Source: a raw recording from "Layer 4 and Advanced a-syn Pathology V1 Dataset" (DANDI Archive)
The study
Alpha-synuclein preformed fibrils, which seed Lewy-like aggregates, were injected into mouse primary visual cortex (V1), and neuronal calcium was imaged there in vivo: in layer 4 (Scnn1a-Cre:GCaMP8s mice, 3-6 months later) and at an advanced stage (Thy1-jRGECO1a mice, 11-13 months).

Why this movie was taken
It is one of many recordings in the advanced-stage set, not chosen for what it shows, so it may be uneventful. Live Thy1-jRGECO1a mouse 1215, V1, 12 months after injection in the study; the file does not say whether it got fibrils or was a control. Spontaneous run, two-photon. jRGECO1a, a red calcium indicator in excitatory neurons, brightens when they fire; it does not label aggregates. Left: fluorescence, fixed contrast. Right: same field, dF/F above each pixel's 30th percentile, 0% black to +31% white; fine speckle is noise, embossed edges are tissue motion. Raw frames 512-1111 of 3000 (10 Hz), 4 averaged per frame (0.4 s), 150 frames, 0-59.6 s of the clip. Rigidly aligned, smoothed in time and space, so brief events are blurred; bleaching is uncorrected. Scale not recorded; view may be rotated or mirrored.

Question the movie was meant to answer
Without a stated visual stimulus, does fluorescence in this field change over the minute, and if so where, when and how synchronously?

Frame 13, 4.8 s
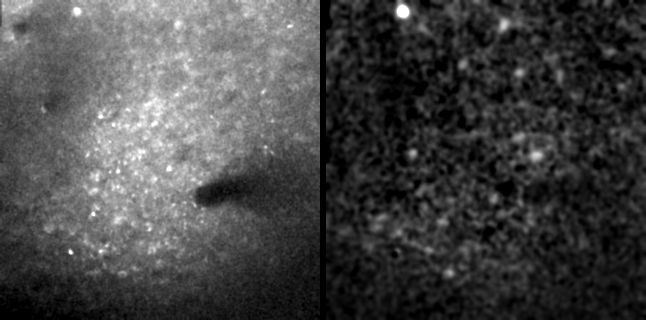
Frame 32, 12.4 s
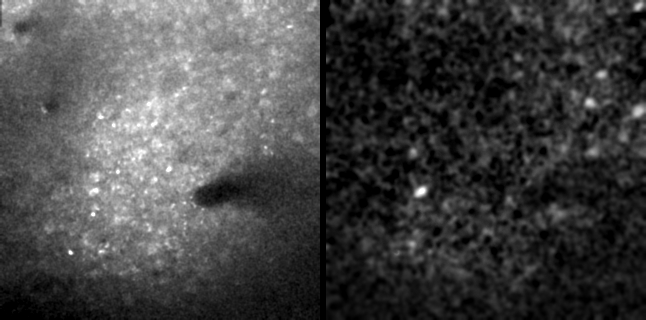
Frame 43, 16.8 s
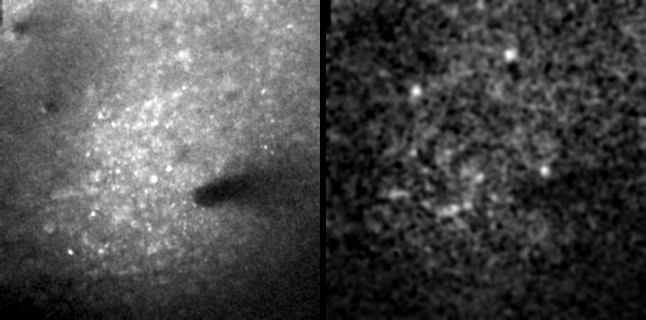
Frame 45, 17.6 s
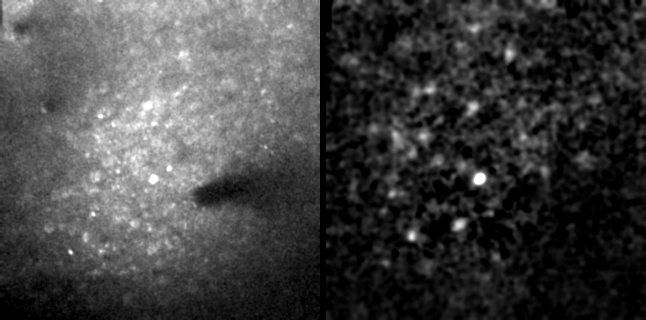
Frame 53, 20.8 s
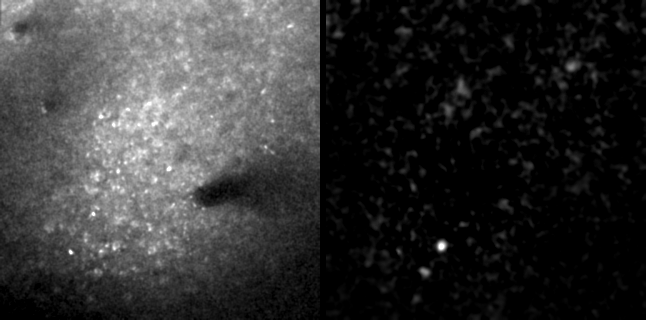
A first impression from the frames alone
One site's three saturating bursts all fall late in, or just after, the movie's three focal-shift episodes. Frames and notes: this site saturates dF/F at about 2.8-4.0, 20.0-20.8 and 40.4-40.8 s. The focal plane clearly shifts only at about 2-4, 17-20 and 38-40.4 s. Its other appearances (about 15.6, 45.6 and 49.2 s) are much weaker. Known: locomotion and arousal modulate mouse V1 cells. Inference: the site may be a cell or process driven by movement or its offset. Simple refocusing fits less well: the site rises and falls while the resting puncta stay equally softened at 3-4 s, and it stays bright at 20.8 s as focus recovers. With only three episodes, chance or a depth artefact is still possible.

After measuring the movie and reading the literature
A V1 cell flashes around brief focus slips
One cell-sized spot in mouse visual cortex flashed around all five brief focus slips seen in two one-minute recordings, six of its eight clear flashes, which fits a nerve cell linked to the animal's movement, although movement was not recorded and a depth artefact is not excluded in the second recording.

What cannot be tested comes first: no running, pupil, reference-channel or depth data are supplied, so movement as a cause is inference.

A cell-sized spot in the lower left of this V1 field brightens by 60, 49 and 42% over its surroundings at 3.2, 20.4 and 40.4 s. Contrast of resting puncta elsewhere drops three times, at 1.6-4.0, 16.8-20.0 and 38.4-40.4 s. All three large bursts peak late in a drop or within 0.8 s after it, at each threshold tried. The observation is confirmed, with one smaller event before a drop, and 'saturating' describing the display only.

A second spontaneous recording of the same mouse overlaps this field. At the predicted position the spot fires in both of that movie's focal drops. Together, 5 of 5 drops have a burst and 6 of 8 clear events belong to one. The lagged correlation exceeds every shift in each movie (p 0.008, the test floor), but removing one event raises p to 0.053 in the first movie and to 0.068 or 0.136 in the second. The 'late' timing repeats only partly: one second-movie burst is near drop onset and another has no drop.

Could refocusing alone make the spot appear? In the main movie, probably not. Equally blurred frames have a median signal near zero, and structure elsewhere predicts blur (R2 0.31) but not the spot (R2 0.02). In the second movie this is open: structure predicts the spot at r 0.53, and few equally blurred frames exist for comparison. Against depth there, it fires once in focus and is weak at the deepest drop. Four-frame averaging and temporal smoothing blur the timing, and lateral jitter could contribute to the contrast loss.

The spot is not unique. Lagged coupling to drops is seen in 5 of 20 and 10 of 29 active sites, against 4% expected, and vanishes when the drops are swapped between movies. A neighbour co-fires in the first movie but its coupling does not repeat. A shared movement or arousal state, recruiting some cells, is the best single account (about 60%); depth (20%) and coincidence (15%) remain.

The dataset record says nothing on this and no source paper was found. The nearest result is stable, cell-specific locomotion modulation in V1 (PMC5289925); locomotion responses in darkness (PMC5030095) and running-linked focal artefacts (PMC7318612) are also known. Fibril-seeded mice show more whisking-responsive cells in somatosensory cortex (PMC8643497), but this mouse's treatment is unknown, so no disease claim is made. What remains is one ordinary example; the full 3000 raw frames with behaviour would settle it.

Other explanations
1. Depth artefact, an out-of-plane cell moving into view: about 20% as the main cause, and it may add to amplitudes. For: real blur; site-blur r -0.27 (main) and -0.46 (second movie); structural prediction in the second movie r 0.53; repetition is also expected of fixed geometry. Against: in the main movie the three-component prediction of the site is poor (R2 0.02) while the positive control, puncta contrast from other pixels, is predicted (R2 0.31); inside dips the site does not rise with blur (r 0.20 and 0.28 with contrast, the wrong sign for this rival); bursts also occur in focus. Limit: blur has no sign, so equal contrast may be opposite depths; most structurally matched frames in checks were sharper than the burst frame.
2. Coincidence: about 15%. Five dips, eight events, post hoc site; dropping single events weakens p to 0.053-0.136 in three of eight cases. The second movie was a test at a fixed position and lag.
3. Population state rather than a special cell: overlaps the best explanation. 5 of 20 and 10 of 29 ROIs pass the lagged test, against 4% expected under shifts (p 0.008 each); with the dips swapped between movies, 1 of 20 and 0 of 29 pass. Some of these may be depth effects.
4. Neuropil brightening mimicking blur: about 5%. Sharpness follows mean brightness (r -0.67), but absolute puncta contrast also falls.
5. Fibril-induced hyper-reactivity: cannot be judged, injection unknown.

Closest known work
Nearest: PMC5289925 (Ranson 2017; opened, passages read): individual mouse V1 neurons have stable and distinct locomotion modulation over 14 days. Same: a cell keeps its coupling across recordings. Differs: running measured there; here inferred from focus, one cell, two runs. What is left as new is only this example and its late timing, which did not hold fully.
PMC5030095 (Pakan 2016; opened): 28% of excitatory V1 neurons locomotion-responsive in darkness, 47% with visual stimuli. Differs: behaviour measured, GCaMP6f.
PMC7318612 (Ryan 2020; opened): axial shifts of several microns with locomotion create false V1 signals in boutons. Same confound; here a cell-sized object, no reference channel.
PMC8643497 (2021; opened): striatal fibrils raise the fraction of whisking-responsive S1 neurons. Differs: area, injection site, measured whisking; this mouse's treatment is unknown.
PMC6181368 (Thy1-jRGECO1a lines): seen in search, not opened.

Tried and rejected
Strict movement-offset rule: rejected by events before, at the start of, or without dips. Depth as the sole cause: disfavoured in the main movie, not excluded in the second. Ten-component structural regression overfits (site R2 -0.29 and -1.01; an earlier version -0.42), so the three-component version with a positive control is used. The ratio sharpness measure alone was not trusted because it follows brightness. The partner's coupling did not repeat (r 0.52 then 0.09), though it lies near the image edge in the second movie. The joint p of 6e-5 is not relied on, since it includes the movie used to choose the site. The between-movie r of 0.82 over 72 active pixels comes from few cells; it falls to 0.43 over all 3219 grid points. Mirrored registrations and the grating movie gave no match.
Processing: four raw frames are averaged and smoothed 1-2-1 in time, so lateral jitter within an average can mimic defocus, and lags under about 0.8 s are not resolved. Rigid alignment leaves shifts below 0.5 px, and axial motion cannot be corrected. The 60 s excerpt limits each movie to two or three dips. These steps would not create a 42-60% local blob, but can distort its timing against blur.

